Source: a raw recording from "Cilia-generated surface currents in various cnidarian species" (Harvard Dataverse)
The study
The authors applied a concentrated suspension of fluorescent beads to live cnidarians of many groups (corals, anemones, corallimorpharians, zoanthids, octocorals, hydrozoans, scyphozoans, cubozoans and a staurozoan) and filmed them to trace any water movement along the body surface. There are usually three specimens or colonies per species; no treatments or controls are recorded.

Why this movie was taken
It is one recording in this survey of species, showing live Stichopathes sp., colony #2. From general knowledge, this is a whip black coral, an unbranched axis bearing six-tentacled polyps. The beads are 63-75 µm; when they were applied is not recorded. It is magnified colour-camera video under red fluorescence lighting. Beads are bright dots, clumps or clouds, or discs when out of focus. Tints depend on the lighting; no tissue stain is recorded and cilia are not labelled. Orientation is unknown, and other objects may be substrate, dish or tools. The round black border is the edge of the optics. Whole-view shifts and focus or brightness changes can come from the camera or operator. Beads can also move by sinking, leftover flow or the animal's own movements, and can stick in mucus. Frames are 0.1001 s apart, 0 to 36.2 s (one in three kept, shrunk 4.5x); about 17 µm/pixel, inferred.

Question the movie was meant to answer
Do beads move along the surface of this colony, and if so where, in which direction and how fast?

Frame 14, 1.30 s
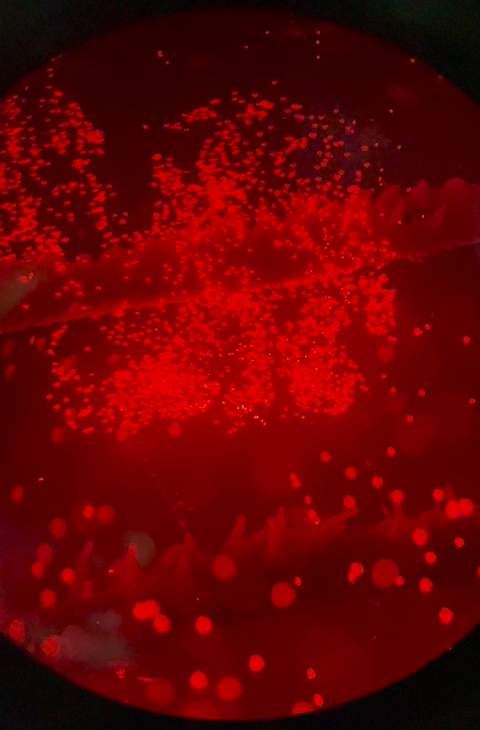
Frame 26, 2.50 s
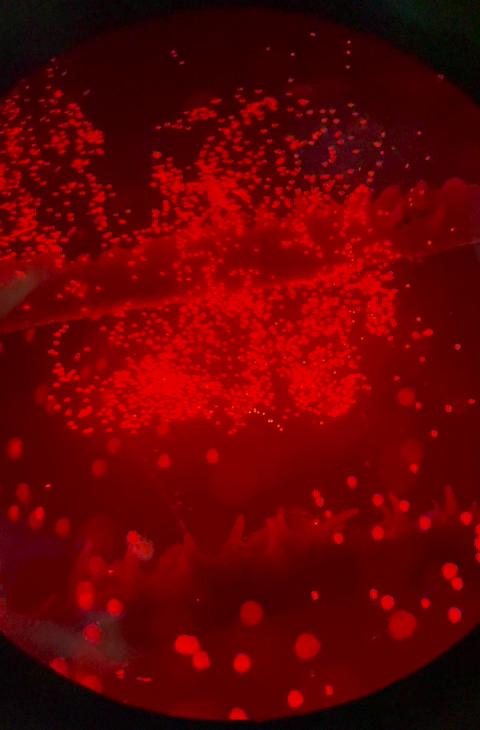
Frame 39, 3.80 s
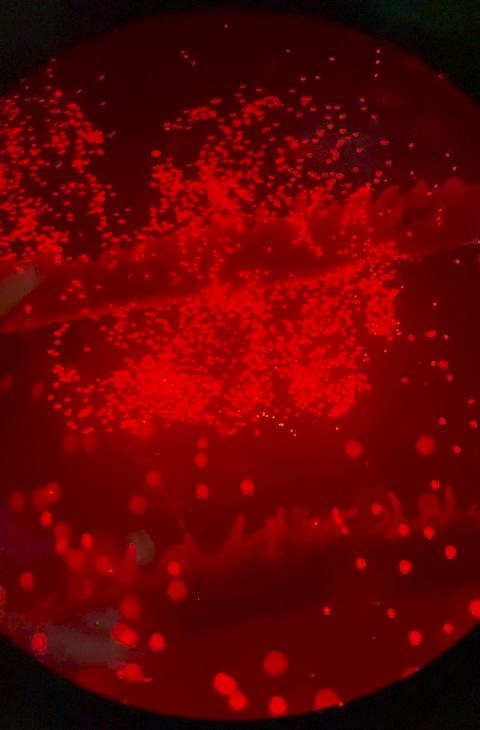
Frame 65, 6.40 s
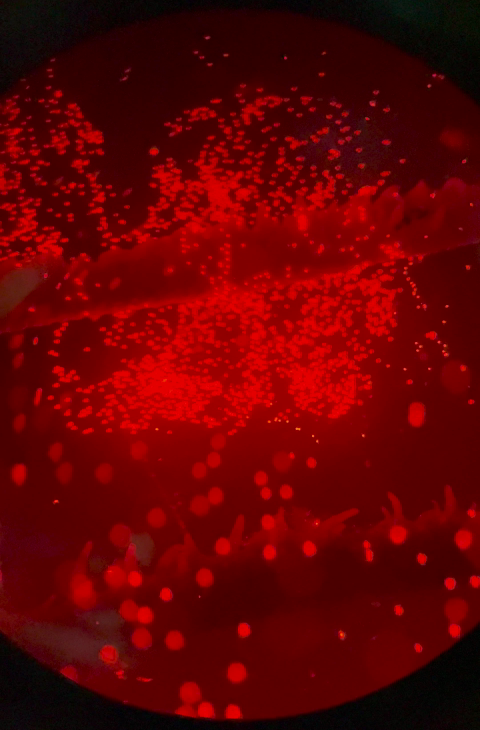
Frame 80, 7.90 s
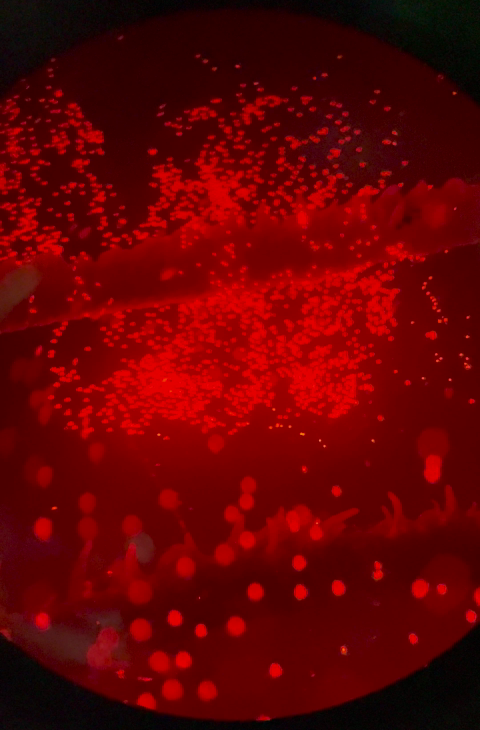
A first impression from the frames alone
A standing surface flow splits across the whip and turns repeatedly toward one polyp. Seen: beads on one face of the whip divide. Some run along the axis near the smoother edge. Others run along mid-whip, then turn at the same place toward one polyp and slow as they climb. Successive beads repeat the turn over about 30 s, across the oblique drift of the open water. Inference: the tissue sets this path, most likely through epidermal cilia, and a dividing line runs along the whip. The uneven supply to neighbouring polyps is unexplained: one gets a streak, one gains a tip clump, others get only a few lodged beads. Polyps might differ in pumping, or one may simply lie at the end of a path fixed by whip shape.

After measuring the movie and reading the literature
Black coral surface flow splits toward its polyps
On one living whip black coral, beads travelling along the stalk divide at a steady line, with 6 of 7 tracked on the polyp side turning and climbing to the same spot while 18 of 18 on the other side do not, a branching flow that the authors' own paper already describes for every polyp.

The deciding tests cannot be run here: no cilia-blocked or bare whip was filmed, and bead height above the tissue is not recorded. What follows is a flow pattern, with its motor inferred.

The pattern is real in this colony. The camera is steady and 0 of 135 floor-bead tracks move. Beads on the whip run along the stalk in narrow lanes and separate at a line. At x=258, 6 of 7 tracked beads on the polyp side end in one column climbing to the polyp edge, and the seventh is lost before the turn. Of 18 on the other side none turns, although only 12 are followed beyond the turning point. All 15 fitted tracks in the turn climb, starting between 0 and 26 s, and they slow higher up. Crops confirm single beads rather than swapped tracks; skipping frames or shrinking the image could not create this.

The tissue is the likely cause. The climb opposes the open-water drift, and beads beyond the column move back into it. In colony #1, 23 of 25 axial tracks oppose the drift along the stalk. Evidence also runs the other way. Climb speed tends to rise with drift (rho +0.62, p=0.08, nine tracks), so independence is not shown, and the axial stream in colony #2 shares its direction with the drift. Gravity remains possible: the dividing line lies near mid-whip and the beads sink slowly. It does not readily explain beads that stay nearly level and then gather into a narrow column. Published work shows cilia and fast surface flow in another Stichopathes.

The single favoured polyp is wrong. In the polyp-side half 54 slow tracks climb and none descends, at many stations; about a third end at the named column. But 47 of the 54 began in the first 10 s, so long persistence is shown mainly for that column. Colony #3 also has turns to several polyps with a weaker bias, 32 climbing to 8 descending. Colony #1 climbs 7 of 7, but with the drift, so it does not test the turn.

The paper built on this dataset, PMC13111671, already states that in Stichopathes the current runs along the stalk and branches to every polyp, and its Fig. 7 maps barriers for the genus; I could not view the figures. What may be left is unequal catchment: 6 beads bypassed two stations and all reached the named column, while 3 of 3 closer to the polyps climbed locally. That is one colony, one dose and bands chosen afterwards.

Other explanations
1) Passive leftover flow steered by whip shape: about 7% as sole cause, perhaps 30% as a contributor to the axial stream in colony #2. For: same axial sense as the drift; weak positive speed-drift correlation. Against: climb opposes drift; beads move back into the column; colony #1 axial motion opposes drift.
2) Gravity, beads rolling off a crest: about 10%. For: line near mid-whip; beads 1.090 g/cm3, sinking below 1 cm/min (about 167 um/s), an upper bound that exceeds the climb speed. Against: beads stay nearly level for 50-100 px then turn sharply into narrow columns. Whip height was not measured, so not excluded.
3) Mucus strands or tentacles carrying beads: about 3% as an alternative to surface current; not tested, and mucus moved by cilia would be a version of the main explanation.
4) Tracking or camera artefact: under 1%.
5) Different pumping strength between polyps, as cause of unequal delivery: cannot be separated from bead placement.

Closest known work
PMC13111671 (opened; Results passages and Methods): same dataset and same pattern, plus FTLE barrier maps for the genus; what is left is numbers for this colony and unequal catchments of neighbouring polyps. PMC13319206 (opened; passages): Stichopathes sp. from the Canaries, epidermal cilia, flow up to the mouth on the polyp side and toward the tip on the polyp-free side, cilia blocked with vanadate; differs in specimens and scale and has no dividing line in passages read. PMC7200650 (abstract only): ciliary vortices in Porites with arrested-cilia comparison.

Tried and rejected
Single-polyp supply: rejected. Independence of climb speed from drift: tested, not established (rho +0.62, p=0.08, n=9); my first draft overstated it. Colony #1 polyp-ward motion as a replicate: rejected because drift points the same way. Short-step speeds lock to whole pixels, so longer spans or line fits were used. Large-sigma tracking mixes surface and open-water beads, used only for direction. Bare a check failed on a missing module. Frames are one in three and shrunk 4.5x: this could lose fast beads or fragment tracks but not create a repeated turn followed bead by bead; the projection in a check was not used for counts. The movie is one 36 s excerpt, and a 2D view cannot show height.

